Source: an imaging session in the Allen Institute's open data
# Inhibitory cells in visual cortex hold a still picture for as long as it is shown

Turn a screen of horizontal stripes upside down and it is still a screen of horizontal stripes. A cell that signals only orientation should not care. Yet in this mouse, 63% of the inhibitory neurons imaged in primary visual cortex (V1) told the two versions apart, and they kept doing so for many seconds while nothing on the screen moved. Most were more active under the same one of the two pictures. A smaller, slower group mixed in among them did the opposite. With vertical stripes, the same half turn made almost no difference.

This lasting signal is one of three that the cells carried. The second was a brief burst whenever the picture changed. The third was a large rise whenever the mouse moved, most widespread near the cortical surface. All three were present at the very first stage of training, when the mouse only had to drink the water it was given.

## The cells and the experiment

Inhibitory neurons release GABA and set how strongly the excitatory cells around them can respond. They come in several families. Parvalbumin (PV) cells inhibit cell bodies, somatostatin (SST) cells inhibit dendrites, VIP cells mainly inhibit other inhibitory cells, and Lamp5 cells dominate layer 1, the thin outermost layer. Here the calcium indicator jGCaMP8s was targeted to inhibitory neurons as a whole. The families were therefore recorded together, and no cell can be assigned to one.

The mouse was a 106-day-old male, head-fixed on a running wheel. A two-photon microscope imaged eight planes of V1, each 400 µm wide, about 11 times a second. They lay 38 to 312 µm deep, from layer 1 to around the bottom of layer 2/3. The account rests on 424 cell bodies, leaving out likely duplicates and cells at the image edge. Activity is given as the percentage rise in fluorescence over baseline (ΔF/F), and differences as percentage points.

The session was the 15-minute introduction to a change-detection task, which in the published protocol uses a static, full-screen grating with no blank between pictures (Garrett et al., 2020, eLife). The grating switched between vertical and horizontal 122 times, every 6 to 12 seconds. Water arrived about 0.12 s after every switch, whatever the mouse did.

There were four pictures, because each orientation came in two versions half a turn apart. I call the horizontal ones A (90°, shown 39 times) and B (270°, shown 22 times). The images themselves were not available. That these two are the horizontal pair follows the usual convention. That half a turn moves the bright and dark stripes to different places is my inference.

## Most cells hold a level that depends on the picture

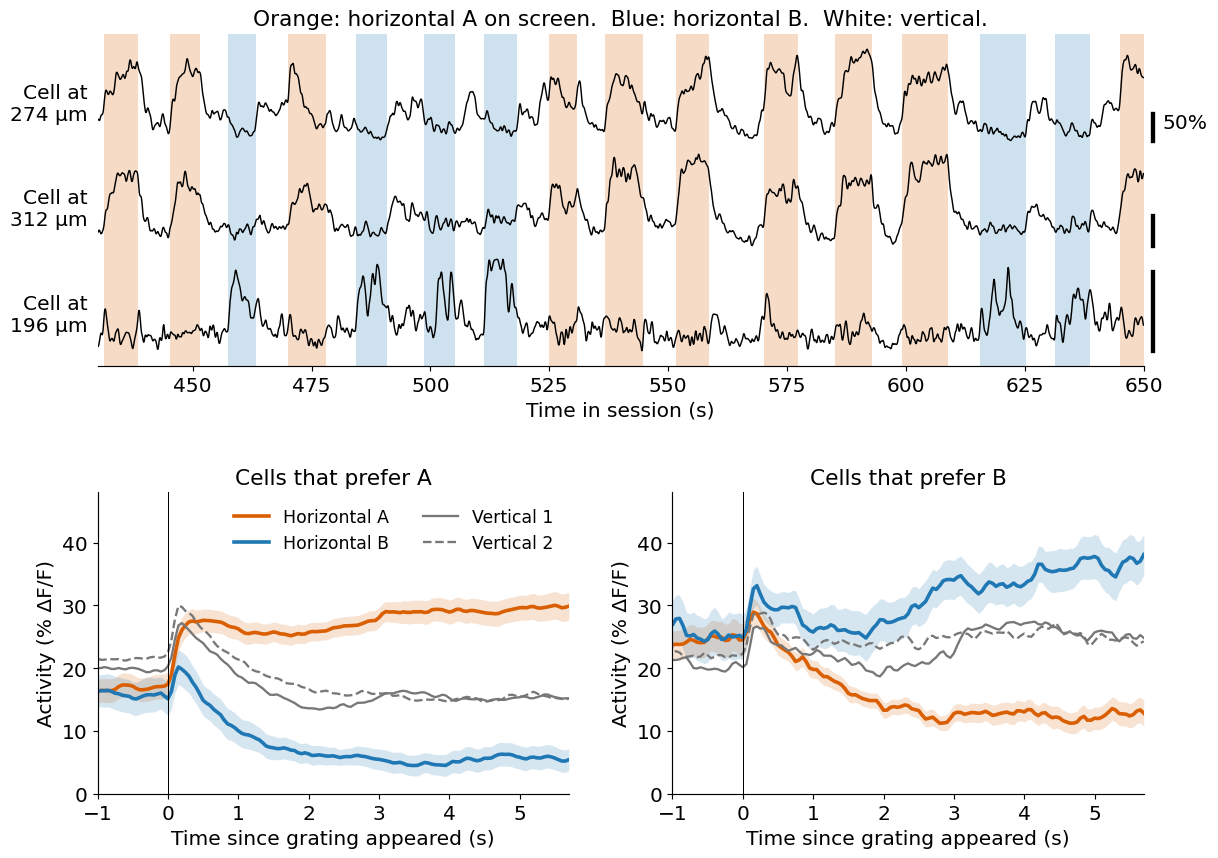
*Top: three of the most selective cells; each scale bar is 50% ΔF/F. Bottom: averages of the more clearly selective cells in each group, with standard errors, measured on trials that were not used to choose them.*

Between 2.5 and 5.5 s after a change, 268 of the 424 cells differed between A and B, after allowing for movement, licking and slow drift. With the labels shuffled, typically no cell did. The split was lopsided: 210 cells preferred A and 58 preferred B. The median A cell differed by 16 points, and the strongest by more than 60. The population identified the picture on all 61 horizontal trials when each was held out for testing. The animal's behaviour alone predicted it no better than chance.

The A cells were pushed in both directions. The more clearly selective ones settled at 29% under A, at 15% under either vertical grating, and at 5% under B. Their average for horizontal stripes was thus almost the same as for vertical stripes, which hides the largest visual effect in the session. Across all cells, the median difference between A and B was 8.8 points, against 2.9 between horizontal and vertical. Orientation was still represented: 139 cells had a lasting preference, 74 for vertical and 65 for horizontal.

The signal outlasted the change by a long way. In these A cells the gap between the two pictures was 13 points at half a second and 24 points at five seconds. It was still 22 points at seven to eight seconds, on the 15 trials that lasted so long. The slow build-up is probably calcium accumulating. Firing estimated from the same traces differed most at onset, then settled at about 40% of that difference. So the cells appear to adapt, but only partway.

Simple artefacts do not account for this. Running speed was alike under A and B (2.1 and 1.9 cm/s). The mouse licked somewhat more under B, but the gap was similar on trials with little and much licking. The change in A cell bodies was about three times that in the surrounding mesh of fibres, the neuropil. Stray light from the screen would not push neighbouring cells in opposite directions.

The likely explanation is that these cells report where the light and dark stripes fall, as the classic simple cells of V1 do, although a difference in overall brightness or pupil size cannot be excluded. The imaged patch sees only a small part of the screen, and stripes in this protocol are about 12° wide. Inhibitory cells are generally thought to pool input from many nearby excitatory cells. Pooling blurs orientation preferences, which differ between neighbours, but preserves whatever the neighbours share, such as lying under the same dark stripe. Mouse V1 also has patches that favour light or dark (Tring et al., 2022, Nature Communications), which could add to the bias. Excitatory cells were not recorded, so this remains a hypothesis.

## A slower minority does the opposite

The 58 B cells were roughly a mirror image. The clearest of them sat at 35% under B, 25% under vertical stripes and 13% under A. But they took longer to get there. Their gap reached half its final size after 1.7 s (95% interval 0.7 to 2.3), against 0.6 s (0.45 to 0.85) in A cells. The lag was plain when the mouse was not running, and uncertain on the fewer trials when it was. Their estimated firing difference doubled over the seconds in which that of the A cells shrank. Only 55% of B cells gave a burst at the change, against 88% of A cells.

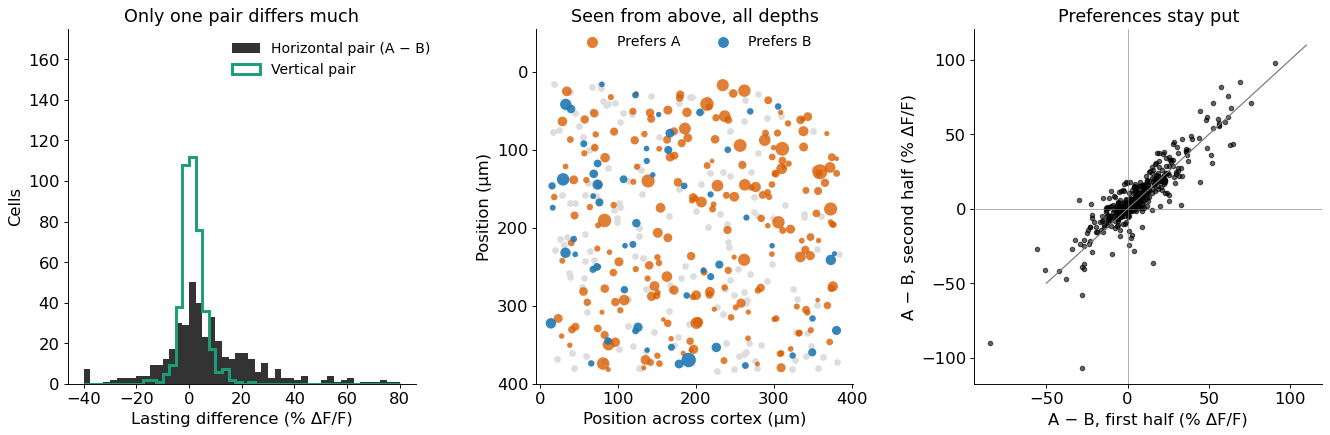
*Left: each cell's lasting difference between the two versions of an orientation, with extreme values gathered in the end bins. Middle: cell positions, with larger dots for larger differences and grey for no preference. Right: each cell's preference in the two halves of the session.*

The two groups were intermingled. The typical B cell had an A cell 32 µm away in the same plane. There was also a gentle slope across the cortex. From one side of the field to the other, A cells rose from 36% to 60% of the population and B cells fell from 19% to 7%. The slope was weak (correlation 0.23) and barely present in some planes. It may follow the map of visual space, but the image also dims in that direction, and allowing for brightness halves the correlation.

My guess is that many B cells are inhibited by A cells and released when those go quiet. SST and VIP cells inhibit each other, and SST cells respond well to large gratings while VIP cells favour small ones (Dipoppa et al., 2018, Neuron). They could fit the two roles. B cells could equally have their own sluggish input of the opposite light-dark sign.

This group is less secure than the first. The neuropil favours A, so the number of B cells depends on how much of its glow is removed: 29 with none removed and 81 with all of it. Their existence and their delay survive either treatment.

## The two vertical pictures look almost the same

If stripe position matters so much, the two vertical gratings should differ too. They hardly did. Not one cell distinguished them by the standard that 268 cells met for A and B, although they were shown as often (28 and 33 times). A faint difference did exist, since the whole population identified the vertical picture on 46 of 61 held-out trials, better than chance.

Eye movements offer one explanation. Head-fixed mice make saccades almost entirely along the horizontal axis (Zahler et al., 2021, eLife). Such movements carry vertical stripes across the retina but leave horizontal stripes in place, so only the horizontal pair would give a consistent image. One result counts against this. Wandering gaze should make responses to vertical stripes more variable from trial to trial, and they were only 4% more variable in the median cell.

The plainer alternative is geometry. This patch of cortex may have looked at the border between two vertical stripes, or the two vertical images may have been nearly identical on the screen. Without the images or eye positions the question stays open. The contrast between the pairs should not be taken as a general property of V1.

## Preferences stay fixed while behaviour shifts

Each cell's preference for A or B was nearly the same in the two halves of the session (correlation across cells 0.89). Of 217 cells that were selective in the first half, 209 leaned the same way in the second, and none reversed significantly. Orientation preferences were also stable (0.79), as were the size of each cell's burst (0.95) and its response to running (0.84).

The mouse, meanwhile, changed. Its overall licking fell from 2.6 times a second in the first 30 trials to 0.9 in the last 30, perhaps as its thirst eased. Over the whole session it licked about once a second before a change, no faster in the following 0.75 s, and 2.4 times a second between one and three seconds afterwards. It was collecting water, with no sign of the quick report that the task later demands.

These 122 pairings of picture and water therefore left the cells' preferences much as they were. That suggests the preferences come from wiring already in place. It says nothing about what days of training may do.

## Every change sets off a fast burst

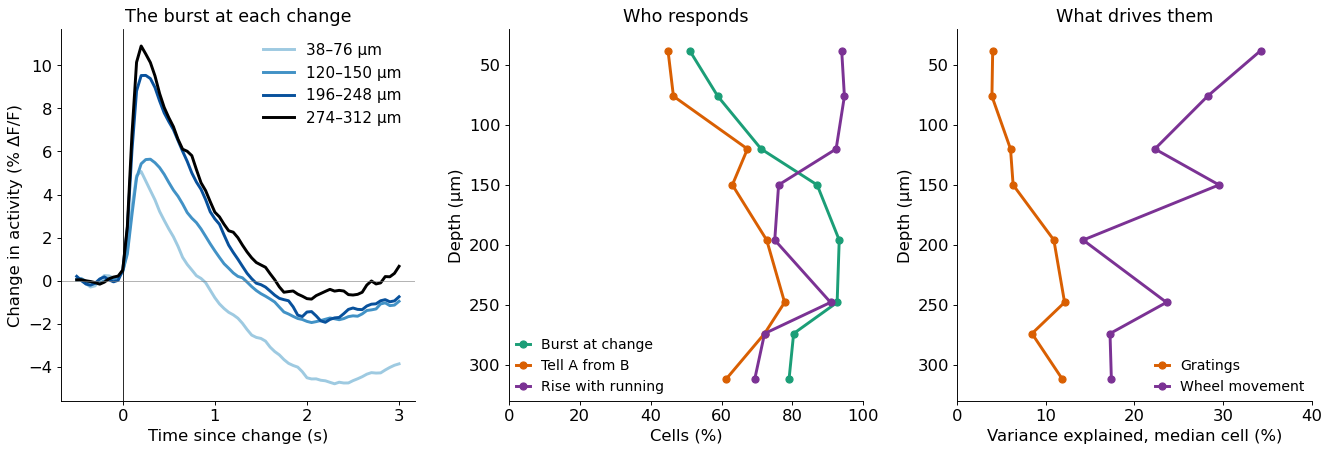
*Left: the average response of all cells to a change, at four depths. Middle: the share of cells with each kind of response. Right: the share of a cell's fluctuations that only the gratings, or only wheel movement, could predict in held-out stretches of the session.*

Three quarters of the cells (324) gave a burst when the grating switched. It averaged about 10 points, reached half its height roughly 60 ms after the logged change, and had fallen by half at 0.9 s. It appeared on 119 of the 122 changes. It was larger on the first ten (12 points, against 9 afterwards) and showed no steady decline over the session.

The burst was nearly complete before the water came and long before the mouse drank, so its onset is visual. It was also fairly indiscriminate. Even B, which went on to lower activity in most selective cells, first drew a burst about two thirds the usual size. The probable source is the volley of excitation from thalamus and layer 4 that follows any abrupt change in the image. Another 27 cells seemed to dip at the change, but their early dip depended on removing the neuropil glow and is doubtful.

About two seconds later, average activity sank below its starting level, most clearly near the surface. This could be mistaken for suppression by reward. However, a running mouse typically halved its speed within half a second of a change, and the dip followed that slowing. Activity fell 7 points on trials when the mouse had been running, but only 1 point on the 12 of those when it kept going, and rose 2 points when it was already still. Once gratings and wheel movement were accounted for, licking predicted nothing further in the median cell. Water accompanied every change, so a reward signal cannot be excluded, but none is needed to explain the dip.

## Movement lifts nearly every cell

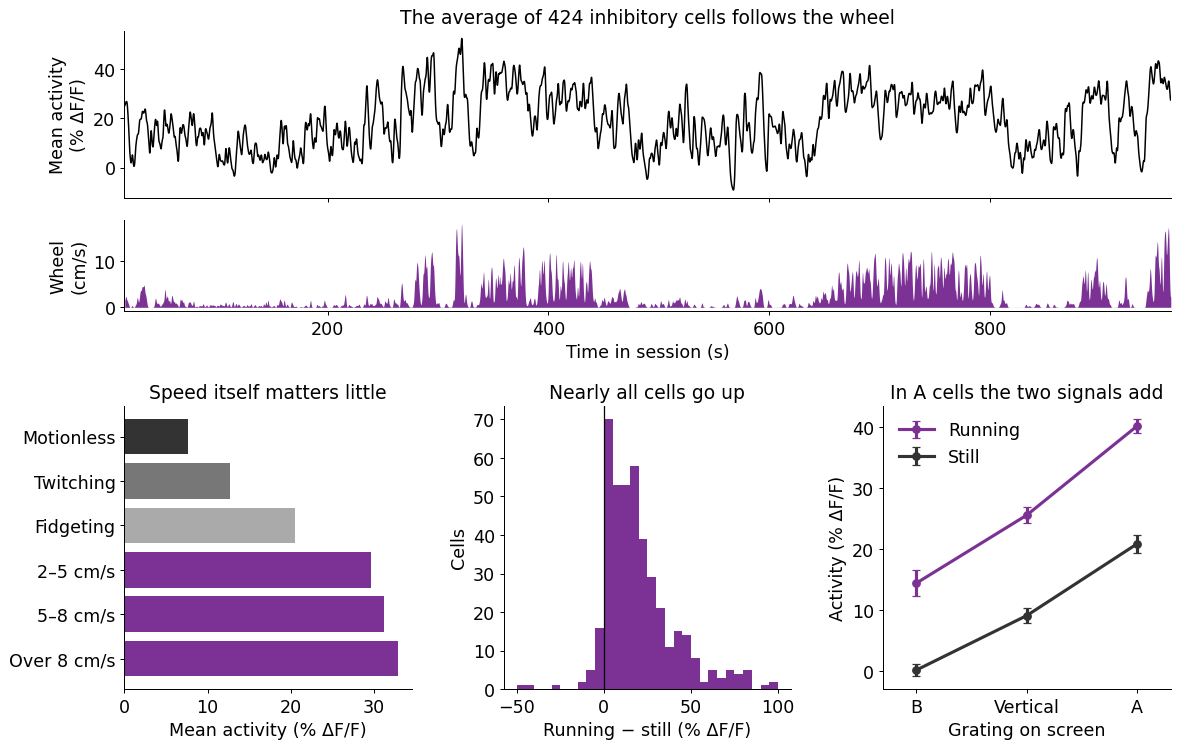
*Top: population activity and wheel movement through the session. Bottom: activity by kind of movement (twitching and fidgeting stir the wheel without advancing it), the effect of running on each cell, and the lasting response of A cells when running or still.*

The mouse ran for 28% of the task, at a modest 6.7 cm/s on average. Running raised activity in 351 cells (83%), by a median of 19 points among them. That is about twice the burst evoked by changing the entire screen. One shared fluctuation made up 37% of the population's variance and followed wheel movement closely (correlation 0.80).

Speed itself mattered little. Mean activity was 8% when the wheel was motionless and 20% when the mouse merely fidgeted, rocking the wheel without advancing. It was 30% at a slow walk and only 33% above 8 cm/s. Fidgeting thus produced half the full effect. The cells seem to follow an active state more than the rate of travel.

Only nine cells fell with running, about as many as chance would give. The three with large falls lay close together in the deepest plane, so a local shift of the tissue could be responsible. The tissue did shift during running, blanking a few of the excluded cells at the image edge. But that is a poor explanation for the general rise, because it should dim some cells while brightening others.

Running mostly added to the visual signals. It lifted A cells by 14 to 19 points under every kind of grating and did not significantly widen their gap between A and B. The average burst was 1.1 times as large during running, which is indistinguishable from no change. Individual cells did vary: the burst grew in 34 and shrank in 27, with 15 of the latter in the deepest two planes. B cells may be an exception to simple addition. Their gap widened from 17 to 31 points during running, though this rests on only seven running trials under B and was weaker without the neuropil correction.

A popular model holds that running excites VIP cells, which silence SST cells and so release the excitatory neurons. It predicts a sizeable suppressed group, which is missing here. The result agrees instead with reports that running raises activity in VIP, SST and PV cells alike during visual stimulation (Pakan et al., 2016, eLife). Acetylcholine is a plausible driver, because inhibitory subtypes that are more active during arousal express more of its excitatory receptors (Bugeon et al., 2022, Nature). Pupil size was not available, so arousal and movement cannot be separated.

## Surface cells mainly follow the animal, deeper cells follow the screen more

The balance of these signals changed with depth. In the two planes in or near layer 1 (38 and 76 µm), 55% of cells gave a burst and 46% told A from B. At 196 to 248 µm the figures were 93% and 76%, and they eased to 80% and 67% in the deepest planes. Running showed the reverse trend, raising 94% of the shallowest cells and 71% of the deepest. The size of that rise stood out only in the top plane, at a median of 30 points against 11 to 23 in the others.

In the median shallow cell, wheel movement alone predicted 32% of the fluctuations and the gratings 4%. In the deepest planes the figures were 17% and 11%. Movement's share fell with depth only once the neuropil glow was removed, except in the brightest cells, where it fell either way. Movement was the better predictor for the median cell at every depth, but its lead shrank from about eightfold to less than twofold.

Just 25 cells (6%) showed no detectable response to the change, the orientation or the version of the grating. Twenty of them lay in the upper 150 µm. They were far from silent: 22 rose with running, and movement predicted 40% of the median cell's fluctuations. Only three cells in the whole sample followed neither the screen nor the wheel. With just four pictures tested, the unresponsive cells may well answer to other images.

Known anatomy offers a reason for the gradient. Layer 1 receives long-range feedback and neuromodulatory fibres, whereas deeper cells lie closer to the visual input ascending from layer 4. The mixture of cell families also changes with depth, and this session cannot separate the two influences.

## What this means for the circuit

In this one patch of one mouse, inhibitory activity between changes was far from a neutral baseline. Its level depended on whether the animal was moving and on which still picture was in view. In A cells the two influences were about equally large: they were at least as active in a still mouse looking at A as in a running mouse looking at B. If calcium tracks GABA release, each new picture meets a cortex whose inhibition has already been set by the previous one. Whether that helps the mouse notice a change, once it has a reason to, is a question for later stages of training.

